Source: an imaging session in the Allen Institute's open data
# Inhibitory cells of visual cortex hold a standing picture, and running can flip one part of it

A striped pattern that stands still on a screen might be expected to fade from the visual cortex within seconds. In this mouse it did not fade, even from the inhibitory neurons, which are often described as broadly tuned regulators of their neighbours. Half a minute after a grating appeared, they still signalled which way its bars ran.

They also signalled something the task never asked about: which bars were black and which were white. For horizontal bars, this signal was about as strong as the signal for orientation, and it survived everything the mouse did. For vertical bars it was weaker at rest and tended to reverse during the faster runs, as though black and white had been swapped. The likeliest reason is that mice move their eyes sideways, although eye position was not available to confirm it.

All of this rode on much coarser swings that the cells shared. The population surged when the picture changed, surged just as high when the mouse licked at nothing, and rose about four times as far when it ran.

## The cells and the task

Inhibitory neurons are a minority in the cortex, and they control when and how strongly the excitatory majority fires. Other work divides them into families. Parvalbumin cells inhibit cell bodies, somatostatin cells inhibit dendrites, VIP cells mostly inhibit other inhibitory cells, and the cells of layer 1 act on the uppermost dendrites. In this five-month-old male mouse, the calcium indicator jGCaMP8s was directed to all the families together, so none can be identified here.

The recording followed 586 cell bodies in primary visual cortex for an hour, about 9.5 times a second. They lay in eight planes, 37 to 331 µm deep, under one patch 400 µm wide. Activity is given as ΔF/F, the percentage by which fluorescence exceeds its baseline, and differences are given in points of that percentage.

The mouse was at the first stage of a change-detection task in which water has to be earned (Groblewski et al., 2020). A static grating filled the screen and occasionally turned by 90 degrees, with no blank in between. A lick within a second of the change earned water, and a premature lick postponed the change. There were 299 changes among four gratings, at 0, 90, 180 and 270 degrees. Following the usual convention and the published design, I take these to be vertical bars, horizontal bars and the negative of each, with black and white swapped. A grating and its negative are said to differ in phase.

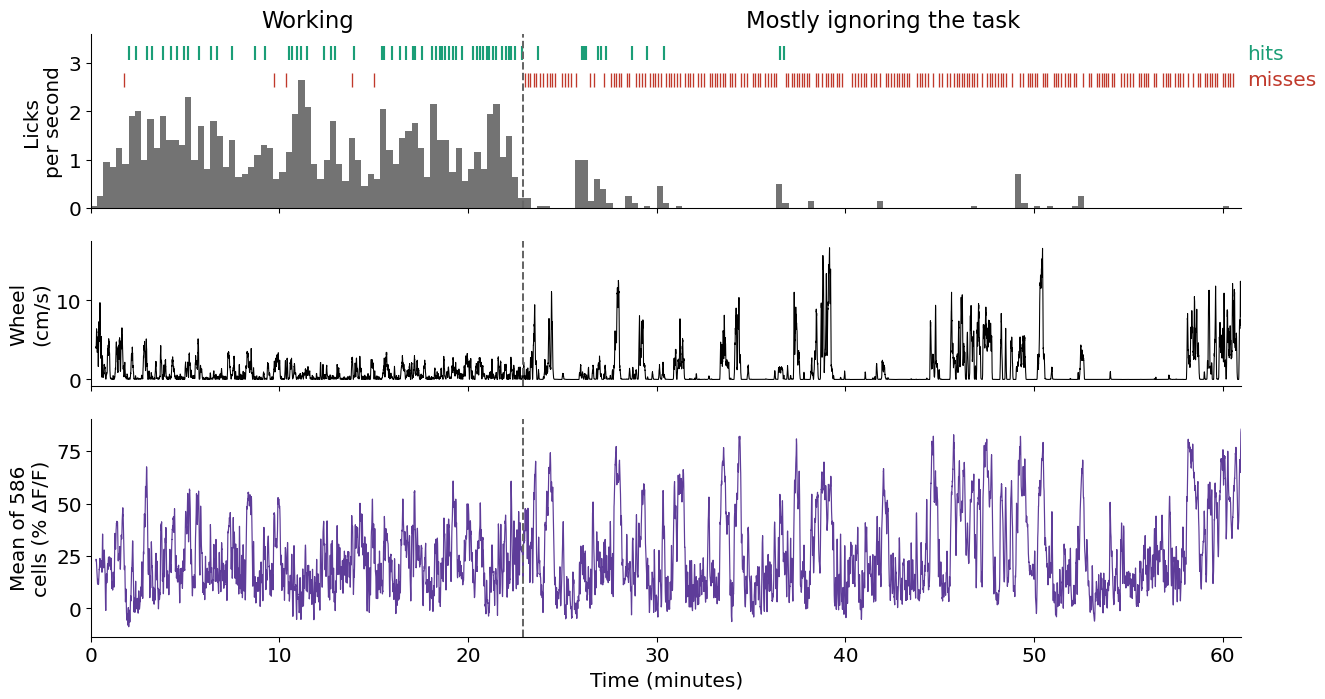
For about 23 minutes the mouse worked, impatiently. It started a bout of licking about every 3.5 seconds and spoiled 84% of its trials by licking early. It nevertheless saw the changes, scoring hits on 55 of 60. Its first lick came 0.35 to 0.75 seconds after 75% of the changes, against 24% of comparable moments without one. Then it largely quit. It hit only 12 of the remaining 217 changes that required a lick and ignored all 17 that brought free water. It alternated between resting and slow running at about 6 cm/s. The same cells could therefore be seen in a working, a resting and a running animal.

## The standing picture

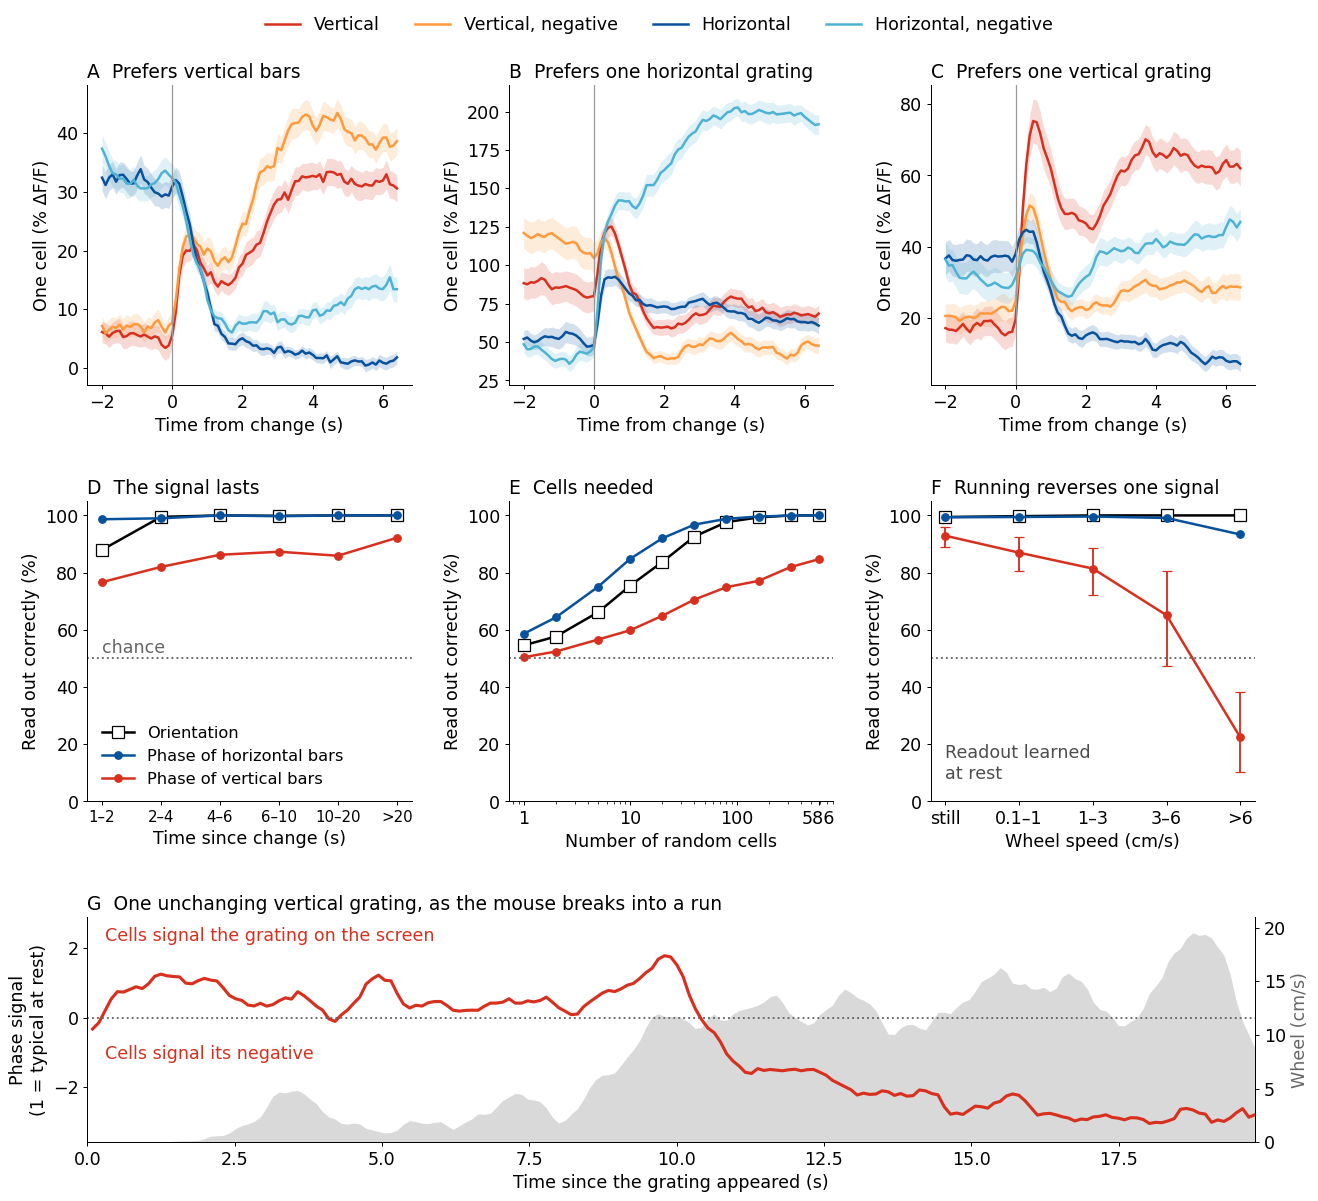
**1. The cells keep signalling a grating for as long as it stays.** Three to six seconds after a change, 297 cells (51%) were more active under one orientation than the other, after allowing for movement and for the overall level of activity. The two orientations claimed similar shares, 139 cells for vertical and 158 for horizontal. Panels A to C show three of the most selective cells. The typical one was more modest, with a difference of 7.5 points.

Together the cells were almost infallible. One second of their activity identified the orientation 99.9% of the time, in stretches of the session that had not been used to learn their preferences. This held even in the 28 presentations that lasted beyond 20 seconds, when the signal still had about 90% of its strength (panel D). Body movements did not seem necessary to refresh it. In 14 long presentations during which the wheel stayed still, the readout was still perfect beyond ten seconds.

The information was widely spread. With three seconds of activity, 20 randomly chosen cells gave the orientation correctly 84% of the time, 40 cells gave 94% and 80 gave 98% (panel E). The three best cells alone also gave 98%, and every plane, including layer 1, gave at least 92%. Wheel movement and licking predicted the orientation no better than chance.

The probable source is continuing input from the eye, relayed by excitatory cells that never adapt completely. Small eye movements may help to sustain it. Nothing here requires a memory, since the picture was always present.

**2. A horizontal grating differs from its negative as much as from a vertical grating.** The two horizontal gratings were distinguished by 323 cells (55%). Across all cells, the typical (root-mean-square) difference between them was 13 points, compared with 12 between one horizontal and one vertical grating. Twenty random cells told them apart 92% of the time, and the single best cell managed 95%. The two vertical gratings were far less distinct. Only 56 cells (10%) separated them, the typical difference was 5 points, and the entire population reached only 83%.

The overall level of activity, discounted in those counts, also depended on phase, mainly when the mouse moved. One horizontal grating held the population 6 points above the other, and about 300 cells favoured it against 80 for its negative.

On top of this shared bias lay a weak map. Selective cells within 80 µm of each other across the cortical surface, but in different planes, leaned towards the same phase 57% of the time. Cells more than 160 µm apart agreed 47% of the time (p < 0.001). Orientation preference showed no such clustering, at 50% and 49%. The surrounding mesh of labelled fibres showed the same map and the most selective cells hardly did, so stray light could contribute to it. Stray light is unlikely to explain the selectivity itself, which was about four times larger in the selective cell bodies than in the mesh.

A small patch of visual cortex looks at a small part of the screen, so swapping black and white can reverse most of what it sees, and the map may simply trace the bars. Mouse visual cortex is also known to contain patches dominated by responses to light or to dark (Tring et al., 2022). My guess is that inhibitory cells inherit this local bias from their neighbours.

**3. Running tends to reverse the phase signal for vertical bars, and spares that for horizontal bars.** While the mouse was still, one second of activity identified which vertical grating was showing 93% of the time. As the wheel sped up, the same readout fell through chance (panel F). When the mouse averaged more than 6 cm/s over two seconds, the readout was right only 22% of the time (95% interval 10 to 40%, from just 76 seconds in 23 presentations). The cells were mostly signalling the negative of the grating on the screen. At the same speeds, horizontal phase was read at 93% and orientation at 100%.

Panel G shows one of the clearest reversals. Of 72 cells that distinguished the vertical gratings at rest, 59 leaned the opposite way in the faster runs, against 60 of 292 for horizontal phase. The new pattern was consistent, since a readout learned from other fast runs was right 91% of the time. The reversal also held within the period after the mouse quit.

Head-fixed mice are known to make rapid eye movements of 10 to 20 degrees, mainly horizontal, when they try to turn their heads (Meyer et al., 2020). A sideways shift slides the eye along horizontal bars and changes little on the retina. The same shift carries it across vertical bars and can exchange black for white. If the eyes settle about one bar's width to the side during a run, cells that faithfully report the retinal image would behave just as these did.

That explanation is an inference, and it may not be the whole story. Vertical phase was the weaker signal even at rest, when only a quarter as many cells carried it. This patch of cortex may happen to look at the middle of a horizontal bar but near the edge of a vertical one, which would make the vertical signal both small and easy to flip.

## When the picture changes

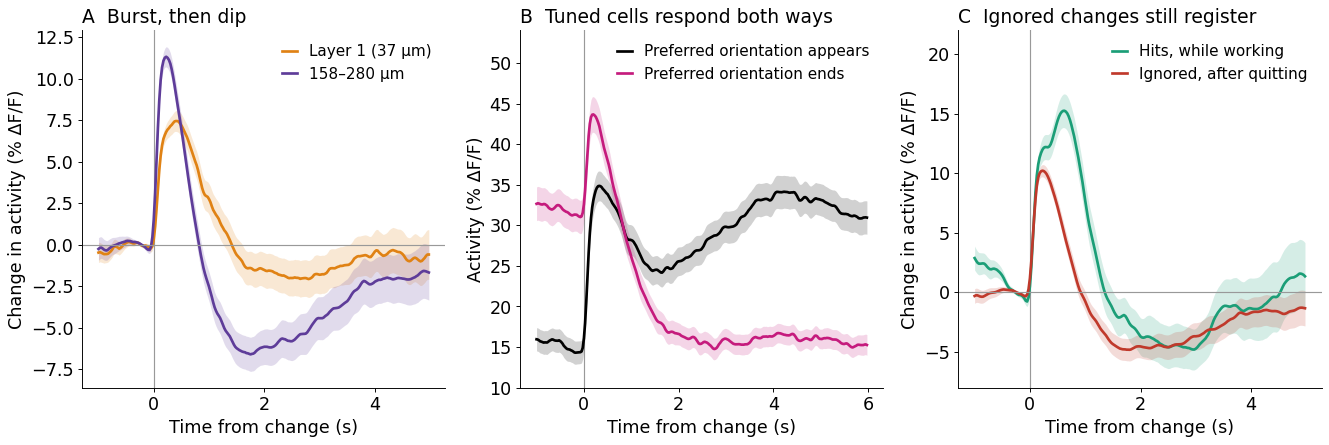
**4. A change brings a brief shared burst, then a longer dip.** Activity rose within a tenth of a second of the change. In the first half second, 84% of cells increased their activity and 4% decreased it. The 130 changes during which the mouse neither moved nor licked show the visual response on its own. The population peaked at 8.5 points after about 0.2 seconds and fell below its starting level by 0.7 seconds. It reached 6 points below at 1.8 seconds and recovered by about 4 seconds. The dip was significant in 69% of cells, and equally still moments without a change had none.

Even tuned cells joined the burst when the change went against them. Among 102 clearly orientation-selective cells, 84% rose briefly when their preferred orientation was taken away (panel B). That rise averaged 10 points, compared with 18 when the preferred orientation arrived. The burst thus already said what had appeared. Within 0.3 seconds its pattern identified the new orientation, and the phase of horizontal bars, 98% of the time. The lasting difference took about four seconds to build, probably in part because calcium accumulates slowly.

The top of layer 1 peaked later (panel A, which shows changes that drew no lick). At 37 µm, 22 of 46 responsive cells peaked later than 0.4 seconds. Between 158 and 280 µm only 14 of 262 did, and the dip there was deeper. In a motionless mouse the contrast was smaller, at 15 of 46 against 12 of 262. It was also not a simple gradient, since only 15% of responsive cells peaked late at 77 µm, but a quarter did in the deepest plane.

The burst probably reflects a volley of excitation from all the places where the screen has just brightened or darkened. The dip could be adaptation of that input, or inhibition among the inhibitory cells themselves. Layer 1 contains cells known to produce prolonged inhibition of dendrites (Abs et al., 2018), and the late responders may be among them.

**5. The visual signals outlast the mouse's interest in them.** In the first quarter second, before any lick, the population rose by 10.9 ± 0.8 points on 47 hits. It rose by 9.5 ± 0.4 points on 218 changes that the mouse later ignored (panel C; means and standard errors, p = 0.16). Largely the same cells responded, with a correlation of 0.90 across cells, and only 13 responded significantly more on hits. The traces parted afterwards, when hits added a second peak around the time of the lick. Movement also mattered: among ignored changes, the early burst was 12.7 points in a moving mouse and 8.0 in a still one. In a still mouse, hits led by about 2.5 points, perhaps because a lick was coming.

Orientation preferences were just as durable. Of 176 cells with a clear preference while the mouse worked, 169 leaned the same way in the last 19 minutes, and none reversed significantly. Early and late preferences correlated at 0.81, close to the 0.84 expected from sampling noise alone. Preferences learned from the working period identified the final gratings' orientation with 99% accuracy.

Phase preferences looked less fixed. For horizontal bars, 77 of 86 cells kept their preference, and for vertical bars only 29 of 46. Running may account for much of this. With running left out, 52 of 57 and 26 of 30 kept it, within the range of sampling noise.

The mouse therefore did not stop responding because these cells had lost the stimulus. More probably its thirst or motivation waned, and the decision changed in circuits further on. Because nearly all hits came early and nearly all misses late, a small effect of engagement cannot be separated from the passage of time.

## What the mouse's own actions add

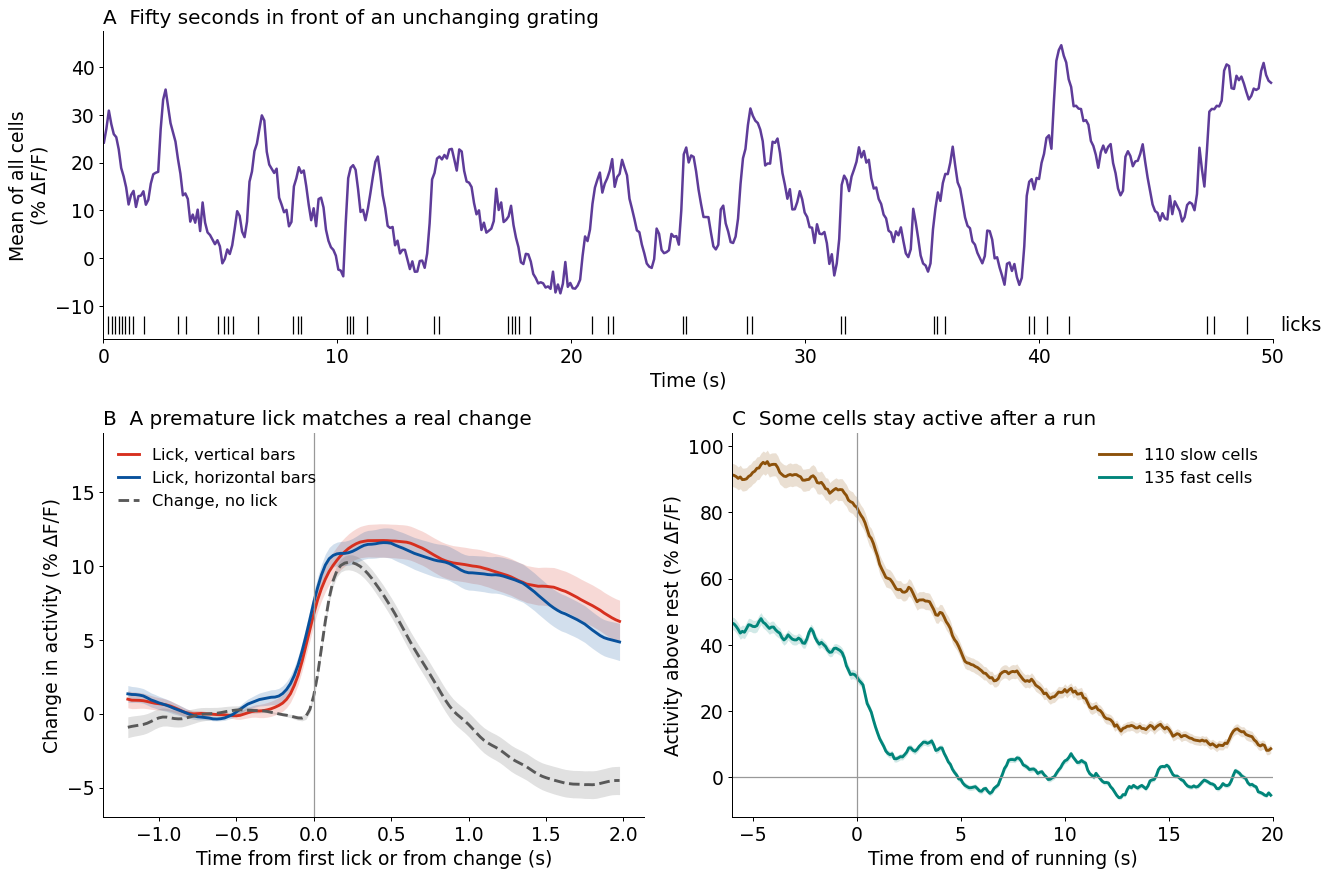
**6. A premature lick lifts the population as high as a real change, in a different pattern.** While the mouse worked, the population rose and fell in time with its impatient licking, even though the screen did not change (panel A). Across 255 premature bouts, 89% of cells became more active, and the population rose by 10.9 points. The rise began nearly 0.2 seconds before the tongue touched the spout and was about 60% complete at contact (panel B).

Locomotion does not explain it, because the surge was 13 points in the 48 bouts with the least wheel movement. Image motion from a sideways eye movement is also unlikely, because the surge was the same size under vertical and horizontal gratings. Nor did licking as such hold the cells up, since activity dipped as far while the mouse drank as after ignored changes. The surge seems to belong to the start of an action.

The surge was not a false copy of the visual response, and it lasted longer. A cell's response to a premature lick predicted its response to a change only weakly, with a rank correlation of 0.33. The height of the population's rise could not tell the two events apart (47% correct), but the pattern across 20 random cells could (90%).

Abrupt surges also continued after the mouse quit, with the wheel still and no licking, about 14 times a minute if small ones are counted. They favoured the same cells as the lick surges (0.61) more than those of the visual burst (0.33). One guess is that both are brief bouts of arousal, which release a lick only while the mouse wants water. Other work links rapid pupil dilations to bursts in the noradrenaline fibres of the cortex (Reimer et al., 2016). Unrecorded movements of the face could equally be involved.

**7. Running gives the largest signal, and some cells hold it for seconds afterwards.** After the mouse quit, mean activity was 13% at rest and 58% during running. Running raised 87% of the cells and lowered 2%, and five random cells were enough to tell running from rest 95% of the time. This agrees with earlier findings that locomotion excites parvalbumin, somatostatin and VIP cells alike when a visual stimulus is present (Pakan et al., 2016).

The cells differed widely in how quickly they followed. Among 345 that tracked the wheel closely, 135 reflected about the last second of movement or less, and 110 reflected the last four seconds or more. After 14 runs that ended in a long rest, the fast cells lost half their extra activity in 0.8 seconds and the slow cells in 4.6 seconds (panel C). Ten seconds on, the slow cells still held 29% of it. Each cell kept its pace, with a rank correlation of 0.90 between an earlier and a later part of this period.

The slow cells gained twice as much from running as the fast ones, with medians of 82 and 41 points. They responded less than half as much to a change of grating, at 4 against 9 points. The fast cells were concentrated at 280 µm, where 49 of them lay. The population thus ranges from quick, strongly visual cells to slow cells dominated by the animal's state. The slow cells may follow acetylcholine, whose fibres stay active throughout locomotion (Reimer et al., 2016). They may also simply clear calcium more slowly, which fluorescence cannot rule out.

## What this hour shows

In this one mouse, early in training, the overall level of inhibitory activity mostly reflected what the animal was doing. The differences between cells meanwhile gave a continuous account of the picture, whether or not the animal was using it. That account included detail irrelevant to the reward, and it may have been tied to the retina more than to the screen.

One session cannot say whether learning shaped any of this. The shared surges were also present in the surrounding inhibitory fibres, so the fractions of cells that joined them may be somewhat inflated. The central guess, however, is easy to test. If sideways gaze is what flips the signal for vertical bars, each reversal should coincide with a shift of the eye.

